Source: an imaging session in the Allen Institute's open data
# Busy on a blank screen, woken by the eye: layer 2/3 of visual cortex in a running mouse

In this patch of mouse visual cortex, switching off the pictures did not switch off the neurons. At any moment, about as many excitatory cells were active in front of a plain grey screen as during a film. But the film rotated through more than half the population, while grey relied on a group of about one in twenty that fired on and off for minutes and that most patterns turned down.

The other surprise was the weight of the mouse's own eye movements. One of the largest population bursts in an hour of stimuli followed a flick of the eye across photographs the animal had just seen 35 times. And about half of what looked like suppression by running could be traced to where the eye was pointing.

## The circuit and the experiment

Layer 2/3 of primary visual cortex (V1) receives the retinal image by way of the thalamus and layer 4, and passes its version to higher visual areas. Its excitatory pyramidal cells fire sparsely, each for particular features in a small part of the visual field, its receptive field. They also receive local inhibition and signals about movement and arousal. What they report therefore depends on the surrounding image, the recent past and what the animal is doing.

A four-month-old female mouse, whose excitatory neurons made the calcium indicator GCaMP6s, was head-fixed on a wheel with no task to perform. Six planes, 146 to 226 µm deep, were each imaged six times a second. Many cells showed up in more than one plane, so 1,198 outlines reduce to about 767 neurons. The screen showed drifting gratings (full-screen or in a patch, with one-second blank gaps), scattered light and dark spots, 118 photographs, a repeating loop of 12 photographs, a repeated two-minute film, and five minutes of grey.

The mouse ran 61% of the time, typically at 30 cm/s. Pupil size could be measured in only 6% of video frames, where it was 29% wider during running. Eye position was available in 95%. Gaze angles below are approximate, calibrated from how receptive fields moved with the eye. "Forward" (towards the nose) and "backward" assume the usual screen layout.

The film drove about 60% of neurons reliably, and 39% distinguished among photographs. Patch gratings evoked selective responses in 28% and full-screen gratings in 22%. Spots revealed a receptive field in 15%, and these fields formed an orderly map across the tissue.

Two measures of activity appear below. A cell is "active" when its fluorescence stands five noise levels above rest, which catches bursts and sustained firing but probably misses isolated spikes. "Inferred spiking" is estimated from rapid rises in fluorescence.

## 1. The display changes which cells fire more than how many

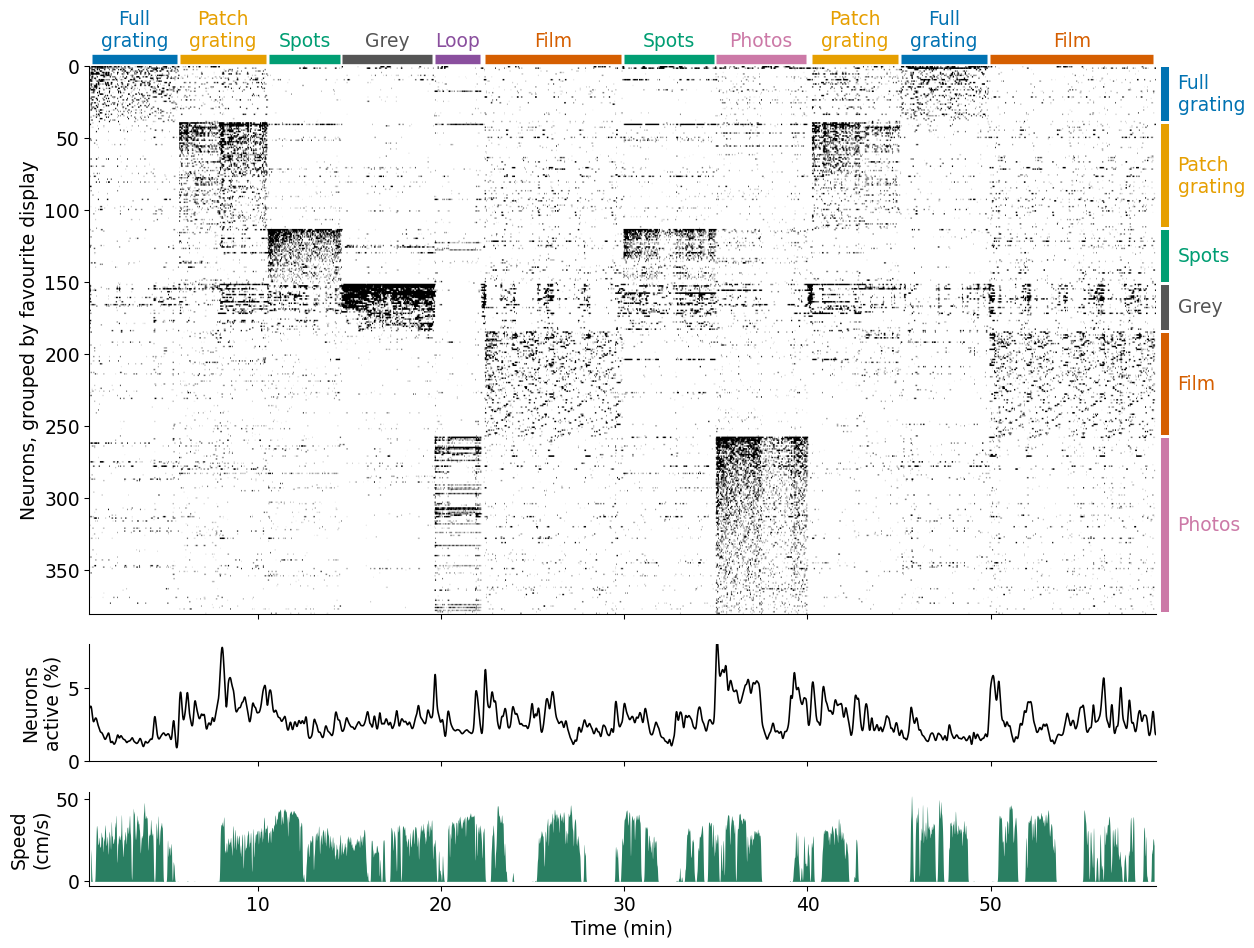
The figure shows the 380 most engaged neurons, grouped by the display they favoured on its first showing (the first half, for grey and photographs). Dark marks are activity. When a display returned, as much as 40 minutes later, its group returned with it.

At any moment 2.7% of neurons were active on grey, 2.6% during spots and 2.9% during the film. Blocks of patch gratings raised this to 3.5% and photographs to 4.2%. Blocks of full-screen gratings lowered it to 1.8%, below the blank screen. Similar totals hid different turnover: over five minutes, 58% of neurons were active more than 1% of the time during the film, but only 14% on grey.

Membership changed with the display. Of the 38 most active cells for one display (the top 5%), 23 to 34 were again among the top 38 on its second showing or second half. Two different displays shared a median of only 5, where chance would give 2. The largest exceptions involved grey, which shared up to 14 cells with the film and 18 with the spots, themselves a mostly grey display. The separation survived when only running periods were compared, and when the glow from surrounding axons and dendrites, the neuropil, was fully subtracted.

Even the same stripes at two sizes recruited different leaders, with only 3 or 4 of the top 38 in common. Cells driven by the patch typically kept just 15% of their fluorescence response when their preferred grating filled the screen. Cells driven by the full screen kept 34% with the patch. Yet 80 of the 87 cells tuned to both sizes preferred the same orientation to within 30°. Size largely decided whether a cell fired, and left its preferred orientation intact.

Loss of response to a large stimulus is the familiar surround suppression, to which somatostatin-expressing interneurons contribute (Adesnik and colleagues, 2012, Nature). Cells preferring the full screen may simply have had fields partly outside the patch. The probable explanation for the whole pattern is narrow tuning combined with shared inhibition, so that each kind of image admits its few best-matched cells and holds down the rest. The groups need not be distinct cell types.

## 2. A small group of cells is most active when there is nothing to see

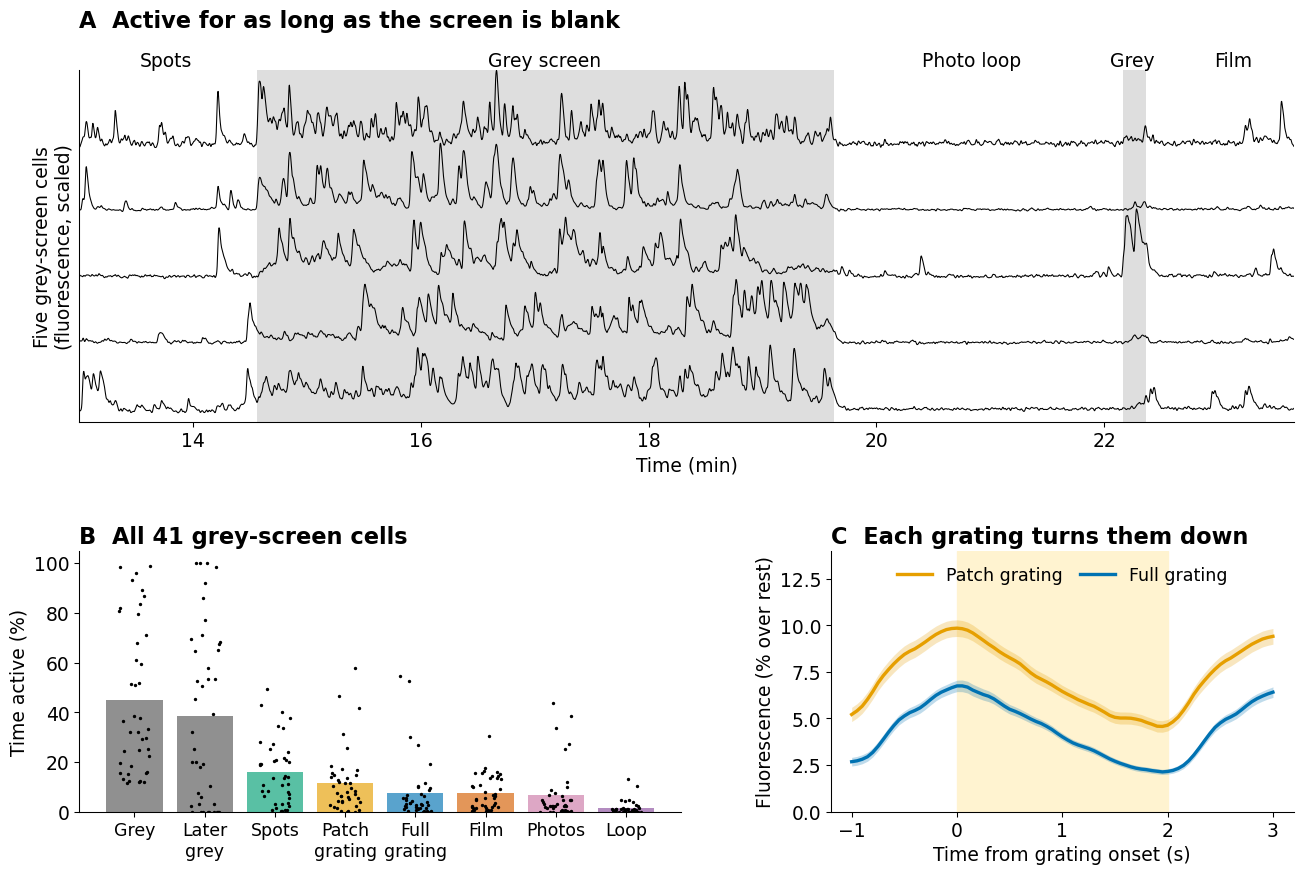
On the grey screen, 86% of neurons were active less than 1% of the time. But 41 cells, 5% of the population, were active more than a tenth of the time, and 17 of them more than half the time. Together the 41 supplied 89% of all active time on grey, and about a third of inferred spiking, which also counts weak events and noise. They were scattered through all six planes without clustering.

Their activity was not a passing response to the end of a stimulus. They were active 44% of the time in the first minute of grey and 52% in the fifth, 45% overall. They fluctuated largely independently, with a median correlation between pairs of 0.03. Nor was it an accident of picking the busiest cells. In two brief later pauses, which played no part in choosing them, they were active 38% of the time and supplied 92% of the active time.

Patterns turned most of them down. Their active time fell to 16% during spots, 12% during patch gratings, 7–8% during full-screen gratings, film or photographs, and 1.5% during the photograph loop. On average, a two-second full-screen grating cut their fluorescence above rest by about two thirds, and 22 of the 41 were significantly suppressed. After the loop, their fluorescence rose 9% above rest in about a second and kept climbing to 28% at ten seconds.

Running did not explain them. They were active 45% of the time on grey while the mouse ran, but only 7% when she ran in front of full-screen gratings. They stayed active (41%) when she paused on grey, although those pauses totalled only 42 seconds and say little about deep rest. They were not indifferent to all images either: about two thirds responded reliably at particular moments of the film.

These neurons resemble the "suppressed-by-contrast" cells known from other work. In mouse V1, high contrast activates somatostatin interneurons and suppresses the VIP interneurons that restrain them, and layer 2/3 pyramidal cells are more active at low contrast (Millman and colleagues, 2020, eLife). A reasonable guess is that the grey-screen cells have a strong standing drive, which is exposed whenever that inhibition lifts. They could instead inherit the behaviour from the thalamus. Either way, strong "spontaneous activity" in this circuit was mostly the work of a particular minority.

## 3. Saccades excite the circuit, even on a blank screen

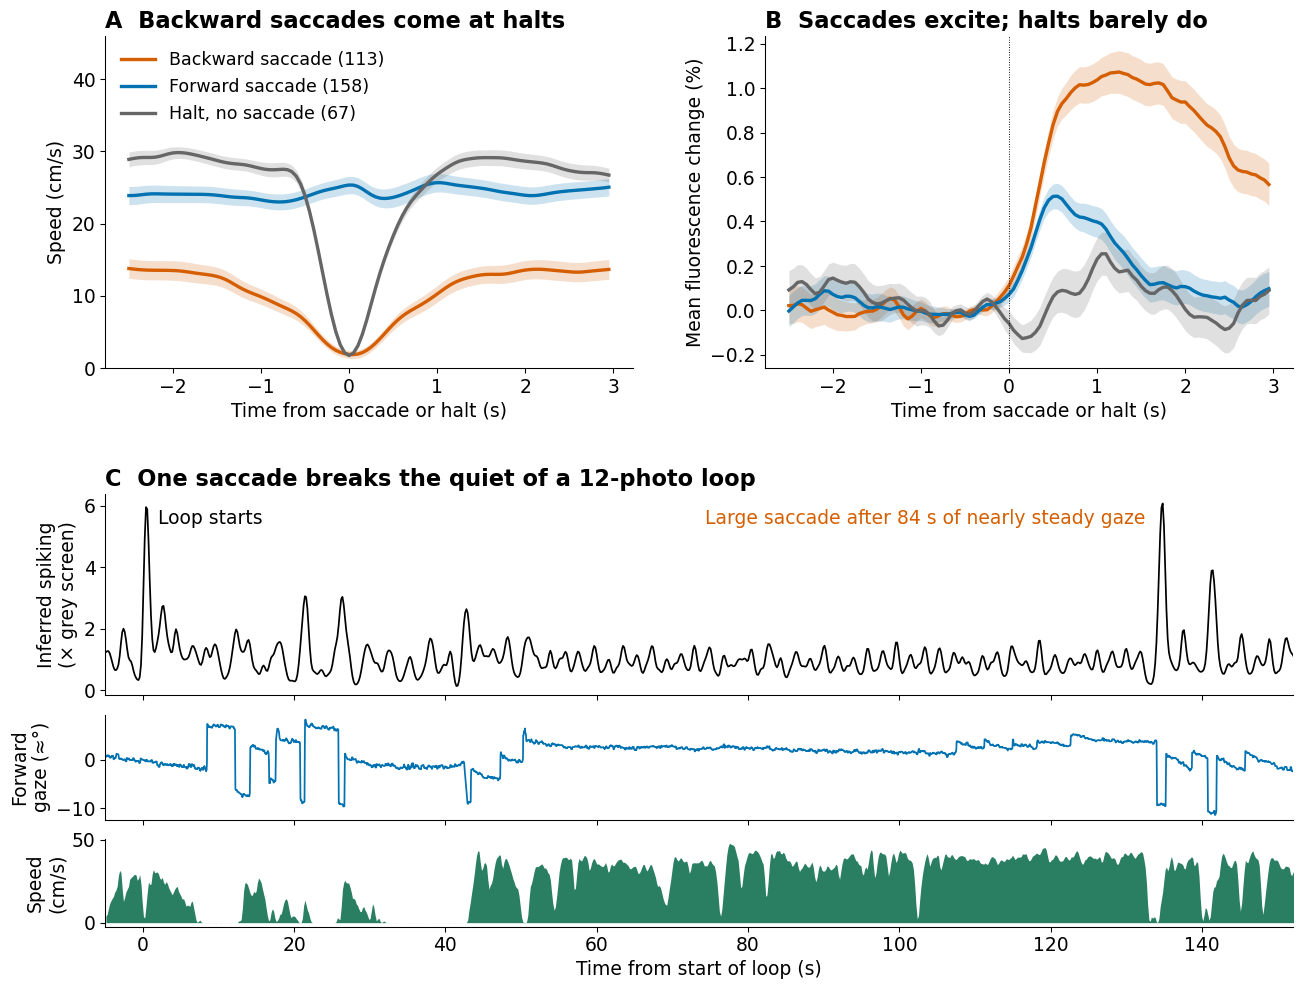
The eye made at least 412 saccades, rapid horizontal jumps of typically 7°, about seven a minute. Their direction was tied to the legs (panel A). Of 161 backward saccades, 90% came with the wheel stopped or nearly so, often about 0.4 seconds into a brief halt. Of the 205 saccades made while running, 92% went forward. Three quarters of backward saccades were followed by a forward one, typically 1.4 seconds later.

After the 271 saccades not closely preceded by another, inferred spiking across the population rose 1.8-fold, against 0.9 to 1.1 at control times. Fluorescence made most of its rise within half a second (panel B). Backward saccades gave a 2.2-fold rise and forward ones 1.6-fold, a difference that disappeared once saccade size, running and time since the last saccade were allowed for.

Halting was not the main cause. In 67 halts without a saccade, inferred spiking rose only 1.2-fold, compared with 2.3-fold for halts with a backward saccade. Saccades also worked when the wheel was motionless throughout (about twofold) and during uninterrupted running (1.7-fold). No pattern had to sweep across the receptive fields, since 26 saccades on the grey screen gave a 2.2-fold rise.

Individual cells were choosy. Backward saccades reliably excited 76 neurons and forward saccades 31, with 11 in common, where chance gave about one. Cells identified by their backward-saccade responses during stimuli brightened by an average of 7% (median 2%) after such saccades on grey, while the rest brightened by 0.3%. Grey-screen cells were over-represented: 39% responded to saccades, against 14% of other cells with strong signals.

Much of the saccade signal was shared with the neuropil. Subtracting the neuropil in full removed about 70% of the average fluorescence response and reduced the responsive cells from 96 to 54. Between 7% and 13% of neurons is therefore a fair estimate.

Other work supplies a likely mechanism. The pulvinar, a higher-order thalamic nucleus, sends the superficial layers of V1 a direction-specific saccade signal that persists when the retinas are silenced (Miura and Scanziani, 2022, Nature). The responses on grey fit that input. They do not prove it, because the screen's edges still moved on the retina, and head-fixed mice make saccades while attempting to turn the head (Meyer and colleagues, 2020, Current Biology). The event may be an attempt to look elsewhere, of which the eye movement is the visible part.

## 4. One shift of gaze made repeated pictures effective again

The loop presented the same 12 photographs every 3.8 seconds, 40 times over (panel C above). On the first pass 8.3% of neurons were active at a given moment, and on the second 5.0%. Later the mouse ran with her gaze confined to about 4° for 84 seconds, and activity settled at 2.0%. This was not drowsiness, since she was running fast. During running, inferred spiking in the settled loop was only 70% of that evoked by the same 12 photographs within the varied set of 118.

Then, on the 36th pass, she halted and her eye jumped about 13° backward. The population produced a burst as large as those at the first onset of the loop, the film or the varied photographs. Eighty-two neurons became active, against an average of 22 at the same point in the preceding 20 passes. Fifty-five of them had been practically silent for more than a minute. Most of the 82 (77%) were photograph-selective cells, and only 26% were regular responders to backward saccades.

Over 1.2 seconds, inferred spiking reached five times the grey-screen level. Backward saccades during other displays typically reached 1.5 times and never more than 3.3. Four earlier backward saccades in the loop, made while the eye was still roaming, reached 1.2 to 2.7. Two halts without a saccade during the steady stretch did little.

Gaze mattered to the representation more generally. While the mouse ran, the population patterns evoked by two showings of the same second of film correlated at 0.32 when gaze matched to about 1°. They correlated at 0.16 when it differed by more than 8°. For photographs the figures were 0.26 and 0.13.

The probable reading is that the circuit had adapted to particular features at particular places on the retina. Moving the eye delivered the old pictures to unadapted cells, with the saccade signal added on top. This rests on one large event and a smaller repeat seven seconds later, and a simultaneous surge of arousal cannot be excluded. It does show that the quiet of the loop was not a general exhaustion of the tissue.

## 5. Full-screen responses fade over minutes while patch responses hold

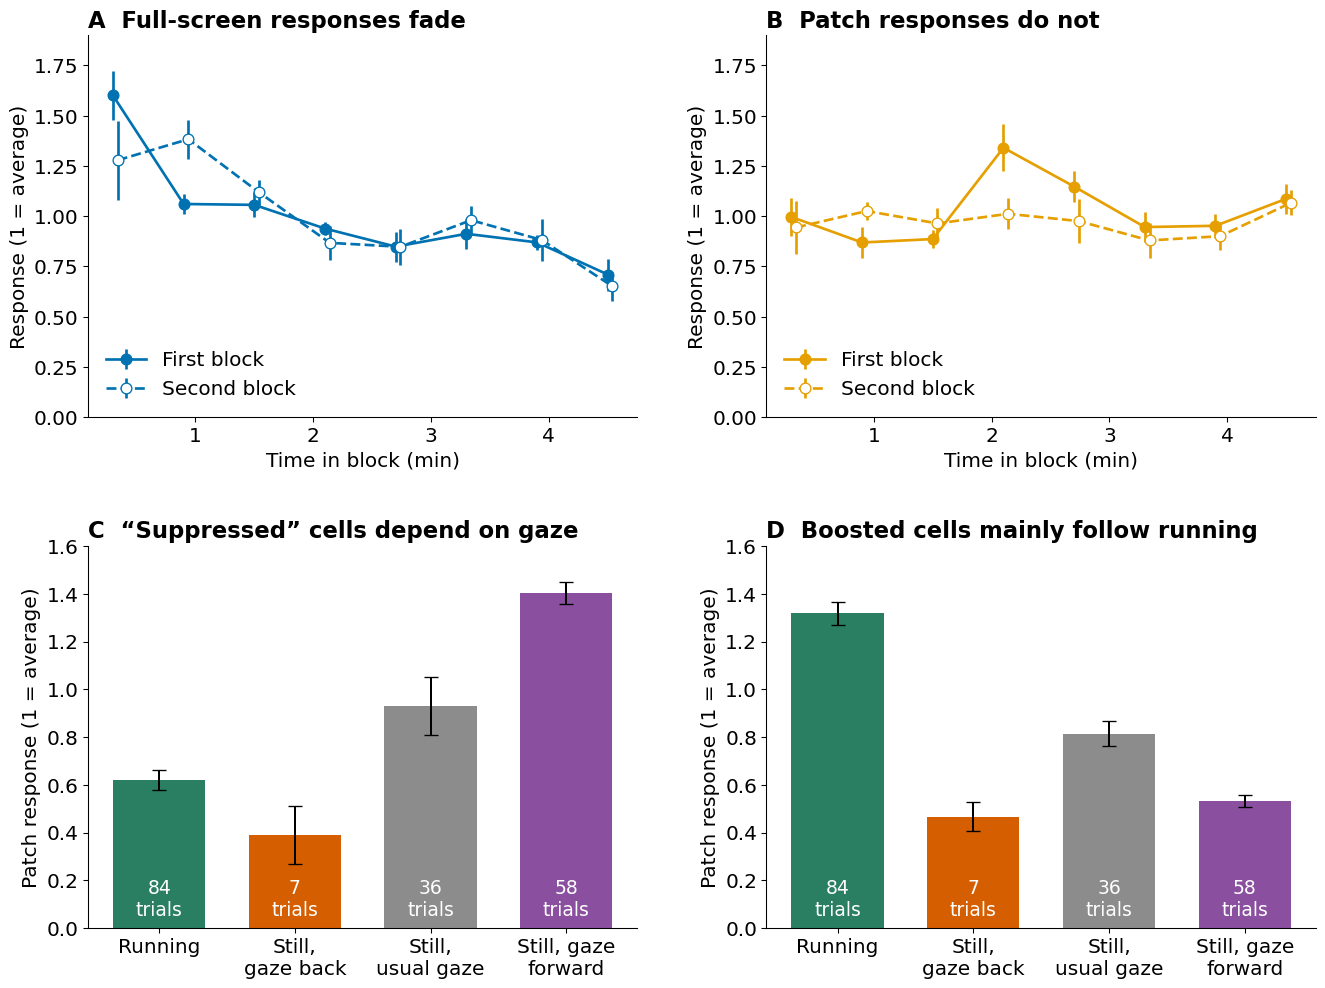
Each grating block lasted nearly five minutes, with directions interleaved. From the first to the last quarter of a full-screen block, the responses of tuned cells fell by 42% in inferred spiking and 33% in fluorescence (panel A). The decline was steepest early. Responses had recovered by the second block, about 40 minutes later, and fell again by the same amount. Responses to the patch did not decline: 0.98 of their average in the first quarter and 1.01 in the last (panel B).

The contrast held within the 87 cells tuned to both sizes, so it did not depend on which cells were sampled. Bleaching or drifting focus would not spare the patch. Falling arousal may contribute, since the sparse pupil readings tended to shrink through the full-screen blocks. However, the fade persisted in running trials alone (25–39%, depending on the measure). The second full-screen block also began with strong responses while the mouse sat still with a small pupil.

That second block started three seconds after five minutes of patch gratings. Prolonged stimulation of the receptive-field centres had therefore not used up the response. The fade seems to need the surround.

The immediately preceding trial mattered less. A grating that followed one of the same orientation evoked 14% less fluorescence, but only 6% less inferred spiking, which was within noise. Lingering calcium may inflate the first figure.

One guess is that surround inhibition strengthens with use. Somatostatin cells in V1 become more active as a grating grows familiar over days (Hayden and colleagues, 2021, Journal of Neuroscience), and a faster, reversible version could produce this result. Adaptation of excitatory input from the surround would do so too. No interneurons were recorded here to decide between them.

## 6. Running boosts some cells, and gaze exaggerates its suppression of others

Running had no single gain. For matched stimuli, it multiplied the inferred spiking of responsive cells by about 1.8 for photographs, 1.3 for full-screen gratings, 1.2 for patches and 1.15 for the film. Four fifths of photograph-selective cells increased. That estimate depends mainly on one long rest, though activity was equally high in the running before and after it.

With the patch, running appeared to split the population. Of 218 tuned cells, 44 responded significantly more during running and 24 significantly less. Slow fluctuations alone would give about 14 of each, but each cell's preference tended to recur in the second block, 35 minutes later (correlation 0.51).

The resting mouse, however, often looked somewhere else. In five of eight rests longer than 40 seconds, including one in each patch block, her eye settled 6° to 9° forward of its running position. With eye position taken into account, only 6 cells remained significantly suppressed, while 26 remained boosted.

Cells chosen in one block and measured in the other show the difference (panels C and D). In the still mouse, the suppressed cells responded at 0.39 of their average with gaze back, 0.93 with the usual gaze and 1.40 with gaze about 8° forward. During running they responded at 0.62, so matching gaze removed about half of their suppression. The boosted cells responded at 1.32 during running and 0.81 during stillness at the same gaze, so most of their boost did not depend on the eye. They fell further, to about 0.5, when the still mouse looked either way.

Geometry is the likely cause of the gaze effect. Forward gaze helped most those cells whose place in the map put their fields furthest back (correlation 0.28), as expected if it carried those fields onto the patch. The forward gaze came from just two rests with a small pupil, so drowsiness may contribute, but the suppressed cells also favoured forward gaze within running trials (correlation 0.3). The boost is often attributed to release from inhibition, although during visual stimulation stronger feedforward drive may also be needed (Dipoppa and colleagues, 2018, Neuron).

## What this session adds

These results come from one hour in one mouse, and the mechanisms are borrowed from other work or guessed. Within those limits, this layer 2/3 population kept a few percent of its cells active whatever was on the screen, and a blank screen had its own active cells. Sustained full-screen or repeated stimulation wore responses down, while dozens of silent cells fired after one movement of the eye. Because eye movements were tied to running and stopping, part of what looked like an effect of behavioural state was probably a change in the image on the retina.

